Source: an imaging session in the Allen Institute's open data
# Deep visual cortex reports pictures a mouse ignores, and goes quiet when it drinks

A mouse runs in front of a screen on which one photograph flashes over and over. When the photograph changes, it can stop and lick for water. This mouse collected the water on fewer than a third of its chances. Yet the excitatory cells recorded deep in its primary visual cortex identified the pictures it ran past as accurately as the ones it reported, and answered them only somewhat more weakly.

The cells were far more sensitive to what the mouse did next. If it kept running, they went on answering the new picture with a modest loss. If it stopped to drink, their response lost three quarters of its size within a second and a half, and then recovered, while the screen did the same thing in both cases. In this patch of cortex, the consequences of a decision weakened the calcium response more than repetition did.

## The circuit and the experiment

The primary visual cortex receives signals from the eye by way of the thalamus. Its excitatory cells each respond to particular patterns in a small part of the visual field, and local inhibitory cells regulate how strongly. The 93 excitatory cells described here lay in one plane 375 micrometres below the surface. That is around the border between layer 4, the main recipient of thalamic input, and layer 5, a main output layer. The layer was not confirmed anatomically.

The cells carried the calcium indicator GCaMP6f and were imaged 31 times a second in a 131-day-old female mouse. For an hour, one of eight natural pictures appeared for 250 ms, followed by 500 ms of grey. The picture changed 322 times, and 194 flashes were omitted. The mouse knew these pictures from 12 earlier sessions. Five minutes of grey screen came before and after the task, followed by ten showings of a 30-second film. The mouse ran for 83% of the task.

A little light from the screen reached the microscope, which confirmed the stimulus timing to about one frame. This light and the glow of surrounding tissue have been subtracted from each cell. Calcium signals favour bursts, so a cell called silent here may still fire occasional spikes. All measurements come from this one session, and other work is identified as such.

## Each picture has a small team of cells

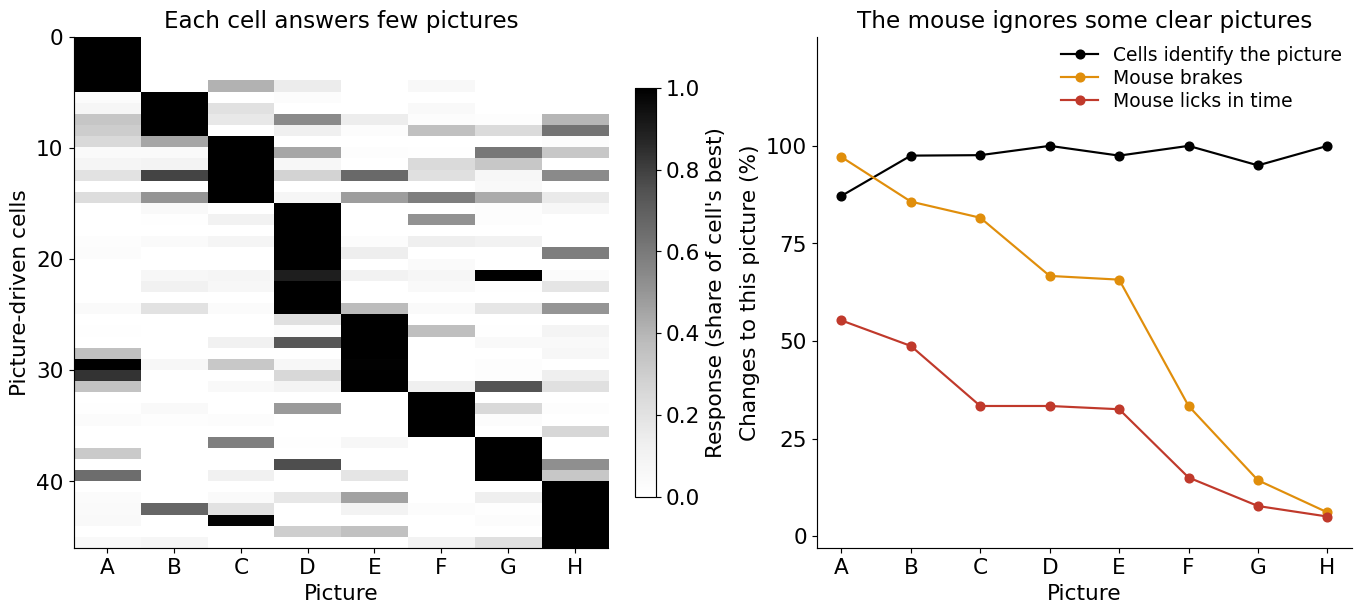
Half of the cells, 46 of 93, responded to at least one picture with a reliable fluorescence rise above 1.5%; counting fainter responses brings the total to about 70. Of the 46, 26 answered only one picture, 13 answered two, and none answered more than four. Each picture recruited a team of 7 to 17 cells, about a tenth of the population on average. The left panel shows responses on trials that were not used to sort the cells. A typical cell's second-best picture drew 32% of its best response, and its third-best drew about a tenth. Cells that shared a favourite were at most weakly clustered in the tissue.

Each cell answered its best picture with a characteristic delay. Among the 33 strongest, the response reached half its peak between 77 and 224 ms after the picture appeared, with a median of 117 ms. Their ranking was nearly identical in separate halves of the trials (rank correlation 0.92). Clear responses to a picture's ending were rare. Three cells responded when a particular picture vanished, the strongest peaking about 200 ms later.

The narrow tuning probably arises because few pictures put the right pattern in a cell's receptive field, and because the thresholds for firing and for a visible calcium signal hide weaker inputs. The earliest cells may be driven directly by the thalamus and the later ones through cortical connections, though the picture itself and indicator speed could also contribute to the delays.

## The cells identify pictures that the mouse lets pass

The mouse licked in time on 91 of 317 scored changes (29%), and on only 2 of 44 sham changes. Its legs revealed more than its tongue. It began to brake 160 to 200 ms after a change, long before its typical lick at 610 ms. Among trials that began with the mouse running, it at least halved its speed on all 84 hits, on 75 of 196 misses, and on 1 of 39 sham changes. Many misses were therefore noticed, and 35 drew a lick within a second, just too late for water.

Braking depended strongly on which picture arrived, as the right panel above shows. Picture A stopped the mouse on 34 of 35 occasions and picture H on 2 of 33. The cells had no such blind spot. Their response to a single flash identified the new picture on 97% of changes in held-out trials, where chance is 12.5%. It did so on every change to picture H, and on all 121 changes that the mouse ran through without braking.

A convenient unit of response size, used from here on, is the response of a picture's team to its fifth or later flash while the mouse runs without licking. The first flash of a new picture evoked 1.30 units on hits and 1.37 on misses, no reliable difference. But misses include changes that the mouse noticed, and braking did go with a larger response. For the same picture at the same stage of the session, the whole population responded about 20% more when the mouse braked than when it ran on. The difference was about 10%, and uncertain, in the team alone, and about 40% in the population's large, sharp calcium events. It was present within the first 180 ms, so it may bias the decision, though attention or the start of the movement could also produce it.

The picture's identity was thus available on missed trials, and much of the limit probably lay in how it was compared with the previous picture and acted on. Unequal detection of different pictures is known in this task (PLoS Computational Biology, 2021; PMC8480767). The pictures were matched in overall brightness, but one guess is that this mouse relied on darkening in part of the screen. It braked for 77% of changes to a picture that cast less stray light and 36% of changes to one that cast more. With only eight pictures, many other features could give that pattern.

## Drinking turns the visual response down

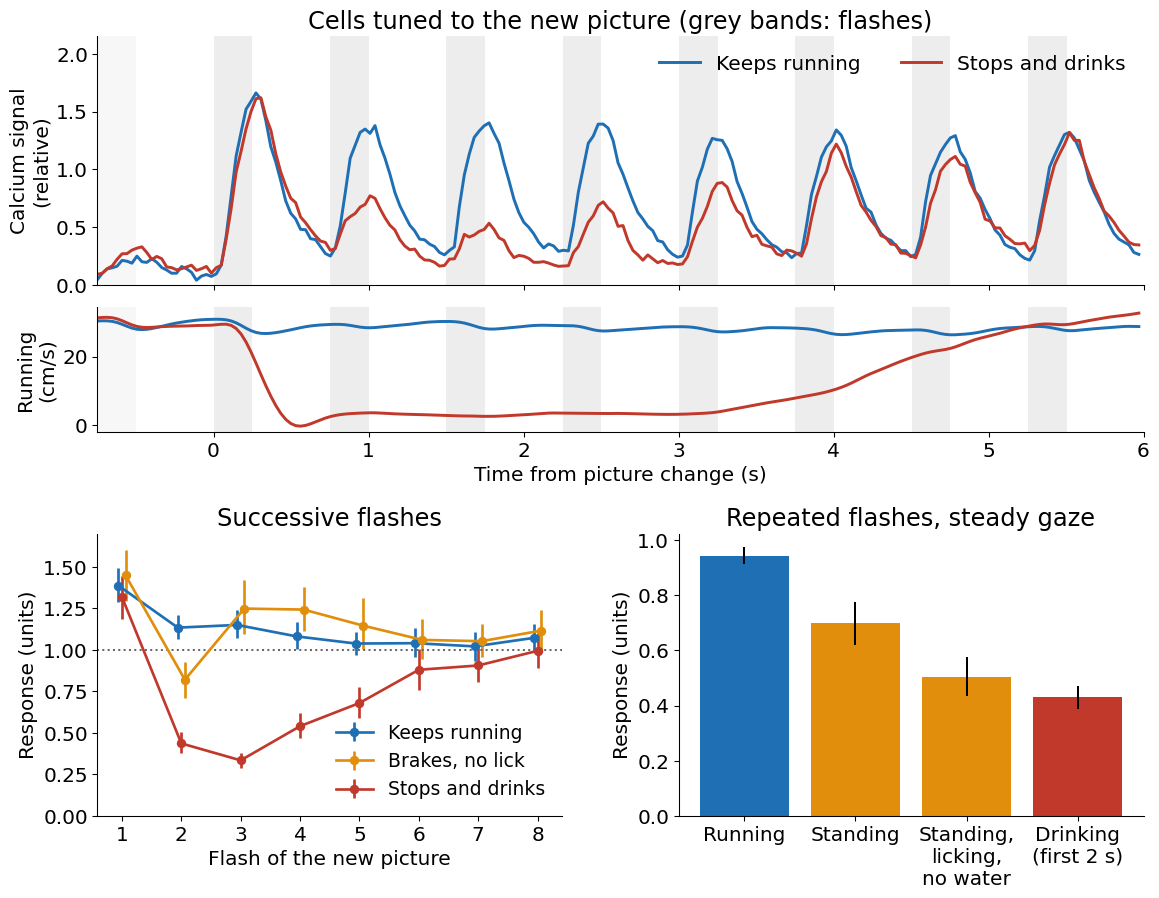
After similar beginnings, the responses diverged. On 123 misses in which the mouse kept running, the first three flashes of the new picture evoked 1.35, 1.13 and 1.18 units. On the 91 hits they evoked 1.30, 0.45 and 0.31. The response then climbed back, reaching 0.89 by the sixth flash, nearly four seconds after the change, as the mouse set off again. Error bars in the figure are 95% intervals.

The drop occurred for all eight pictures, and in 39 of the 42 cells with enough trials. It also cost information. The second and third flashes identified the picture about 66% of the time during drinking (roughly 50 to 80%, depending on how the cells were read), against 99% during continued running.

Stopping explains part of this. When the mouse braked without licking, the second response fell to 0.82, and it rebounded on the third flash as running resumed. Across repeated flashes with a steady gaze, the cells gave 0.95 units during running, 0.70 during standing, 0.50 during standing with unrewarded licking, and 0.43 in the first two seconds of drinking. Most of the loss therefore needed no water. The mouse almost never licked while running, so the effect of licking alone is unknown. One result cuts against a simple effect of locomotion: when flashes after eye movements were included, standing without licking showed no loss at all (1.05).

The duller explanations fit poorly. The eye stayed open, and the drop persisted when the gaze was steady. The tissue shifted sideways by a few micrometres, but resting fluorescence changed by less than 2% in nine cells out of ten. The response of the surrounding tissue, which depends little on focus, also fell by about 40%. The pupil narrowed by only about 6%, mostly after the response had fallen.

Other work shows that running increases visual responses in this area and changes the activity of several inhibitory cell types (eLife, 2016; PMC5030095). The likely mechanism here is withdrawal of that boost, together with a further suppression tied to licking, or to expecting and consuming water. Whether this acts in the cortex or is inherited from the thalamus cannot be told. Either way, a steep decline after a rewarded change can look like adaptation when much of it depends on behaviour.

## Repetition weakens the response, and an eye movement boosts it

With the mouse running, repetition took away about a quarter of the calcium response, from 1.35 units on the first flash to 1.0 by the sixth. In the team, the extra response to a new picture came late: over the first 160 ms it was hardly larger than the response to a repeat. The surrounding tissue, however, already responded twice as strongly at 100 ms. A single omitted flash, which lengthened the grey gap to 1.25 seconds, restored about half of the team's loss (1.17). These sizes depend on the measure. Counting only large, sharp calcium events made the response to a change three times that to a repeat.

Cells differed. Ten of the 46 responded significantly more to a change, and two responded significantly less. One of those two roughly tripled its response over the first six flashes of its picture.

The mouse could also refresh the response by moving its eye. When a rapid gaze shift fell in the grey gap, the next flash of the same old picture evoked 1.21 units, against 0.95 with a steady eye (266 and 1,657 flashes). That is about two thirds of the way to the response to a real change. The boost had largely gone two flashes later. It held at matched pupil sizes, and remained at 15 to 32% at matched gaze positions. A gaze shift before an omitted flash evoked nothing in the team, so the boost needed a picture. The mouse braked after 11% of these refreshed flashes, against 4% of steady ones, but seldom licked after either.

Depressing synapses have been proposed as the short-term memory for this task (PMC8480767). The eye movement result fits that idea, since a shifted picture falls on partly rested inputs. It also exposes a weakness of such a memory, which would confuse a moved eye with a changed world. A rival explanation remains open, because eye movements send a non-visual signal to this area through the pulvinar nucleus of the thalamus (Nature, 2022; PMC9534749), and this could amplify the next response. Too few real changes followed a gaze shift to decide between the two.

## Two cells fire in the gaps

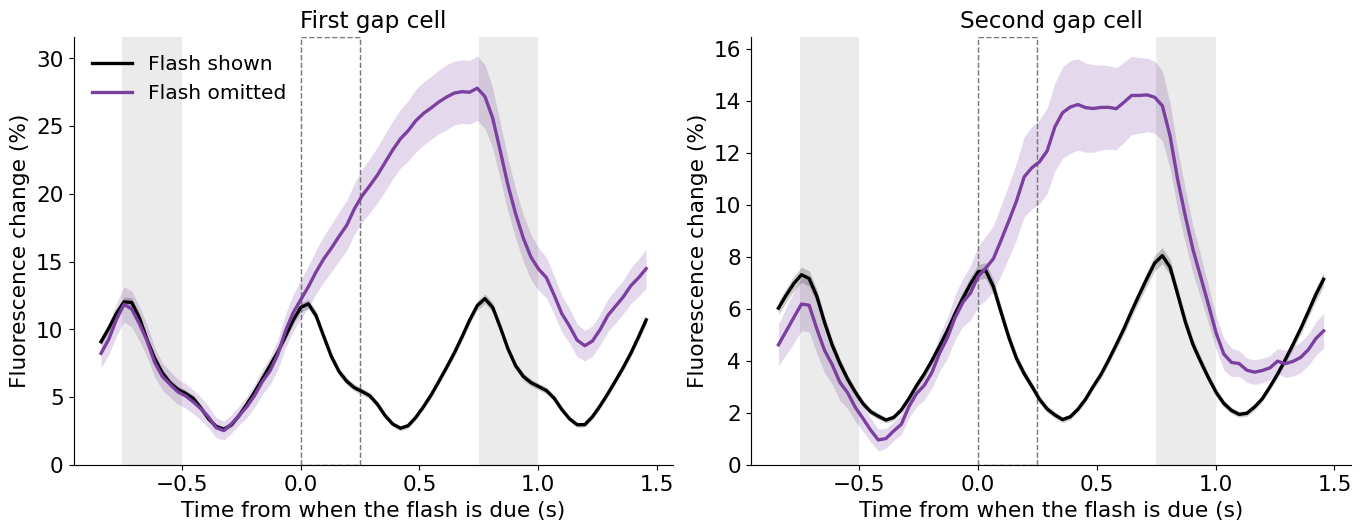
Most cells did nothing when a flash was omitted. Five increased their activity, and two did so strongly. These two, here called gap cells, ran opposite to the picture teams throughout the task. Their signal fell during each flash, turned upward 110 to 180 ms after it ended, and climbed until the next flash cut it off. They climbed after all eight pictures.

When the next flash failed to come, the climb simply continued. The first cell reached a fluorescence change of 28% instead of its usual 12%, and the second levelled off at 14% instead of 8%. Neither showed a step at the moment the picture was due. The first cell rose by 8.3 percentage points in the quarter second before that moment and by 7.5 in the quarter second after. For the second cell the figures were 4.4 and 4.5.

The first cell also carried a trace of what had just been shown. Its level late in an omission ranged from 7% to 41%, depending on the preceding picture. Both cells ramped during uninterrupted running, and both fell silent during drinking. The drinking state therefore suppressed activity between pictures as well as responses to them.

Ramping of this kind is known in the inhibitory cells that express vasoactive intestinal peptide, and was rare among upper-layer excitatory cells in the same task (eLife, 2020; PMC7043888). Electrical recordings likewise found visual cortical firing that ramps through omissions without interruption (Science Advances, 2025; PMC12094227). The simplest mechanism is that each picture inhibits an otherwise active cell, which recovers in the gap. Some rebound is probably added, because the omission peaks were two to three times the cells' average level during running on a plain grey screen. No prediction of the missing picture is required.

## Different cells own the grey screen and the film

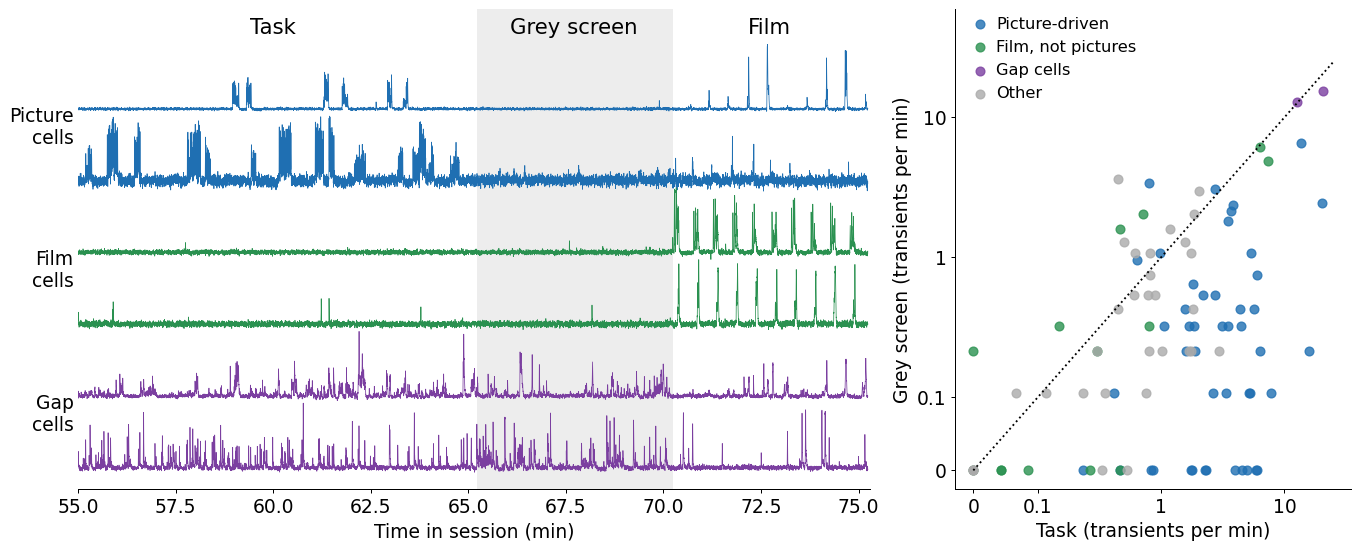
With nothing to look at, most of the population was nearly silent, although the mouse still ran most of the time. The median cell produced one clear calcium transient every five minutes, and 60 of 93 produced fewer than one every two minutes. Five cells supplied 47% of all transients. The two with the most were the gap cells, at about 15 and 13 per minute, which supports the view that pictures interrupt their ongoing activity. The figure shows six example cells, each scaled to its own peak, beside the rates of all 93.

Spontaneous activity bore little resemblance to the picture responses. A cell's strongest picture response was a poor guide to its rate on grey (rank correlation about −0.2). Cells that preferred the same picture were no more coactive than other pairs, with mean correlations of 0.003 and 0.000. There was no sign of the teams reassembling unprompted, although nine minutes of such sparse activity would miss weak coupling.

Quiet cells could still be driven hard. The film evoked strong, repeatable responses in 32 cells, and 15 of them were not among the picture-driven cells. These 15 reached a median fluorescence change of 37% at their favourite moment in the film, against 0.6% for their best picture. Across all cells, the size of the film response was unrelated to the size of the picture response (rank correlation 0.05). The average transient rate hardly differed between task and film, at 2.8 and 2.9 per minute. The film changed which cells produced the transients, and its transients were about a third larger.

Even a change in overall brightness found its own responders. At the start of the recording, when the screen apparently switched from dark to grey, three cells that were otherwise quiet on grey stayed active for several seconds to more than half a minute. This happened only once.

The probable reason for all this is narrow tuning. Eight still pictures sample few of the patterns these cells prefer, while a film adds motion and many new views. The film was also less familiar and came when the pupil was widest, so novelty and arousal may have contributed.

## Responses grew while performance faded

From the first quarter of the task to the last, the hit rate fell from 42% to 19%. Over the same period the response to repeated pictures during running rose from 0.83 to 1.15 units, and the response to changes rose from 1.12 to 1.58. Spontaneous transients were twice as frequent after the task as before it.

The rise was uneven: 16 picture-driven cells strengthened significantly and 7 weakened, and the response of the surrounding tissue did not grow. The pupil widened by about a quarter, so growing arousal, or more light entering the eye, is a plausible cause. Slow movement of the tissue probably contributed too, since cells whose resting fluorescence rose tended to gain response (rank correlation 0.34). The rise should therefore not be read as learning. It does show that the mouse's fading performance was not accompanied by a fading visual signal in these cells. One guess is that the mouse was simply less thirsty.

## What this patch of cortex does

These cells provide a sparse and accurate report of what is on the screen, carried by small teams that are nearly silent without their stimulus. A few spontaneously active neighbours mark the intervals between pictures. The report is available whether or not the mouse acts on it, but its strength is not fixed. A new picture raises the calcium response by about a third, an eye movement by about a quarter, and drinking cuts it by up to about two thirds. A downstream circuit that detected change from response size alone would need to know what the eyes and body had just done.

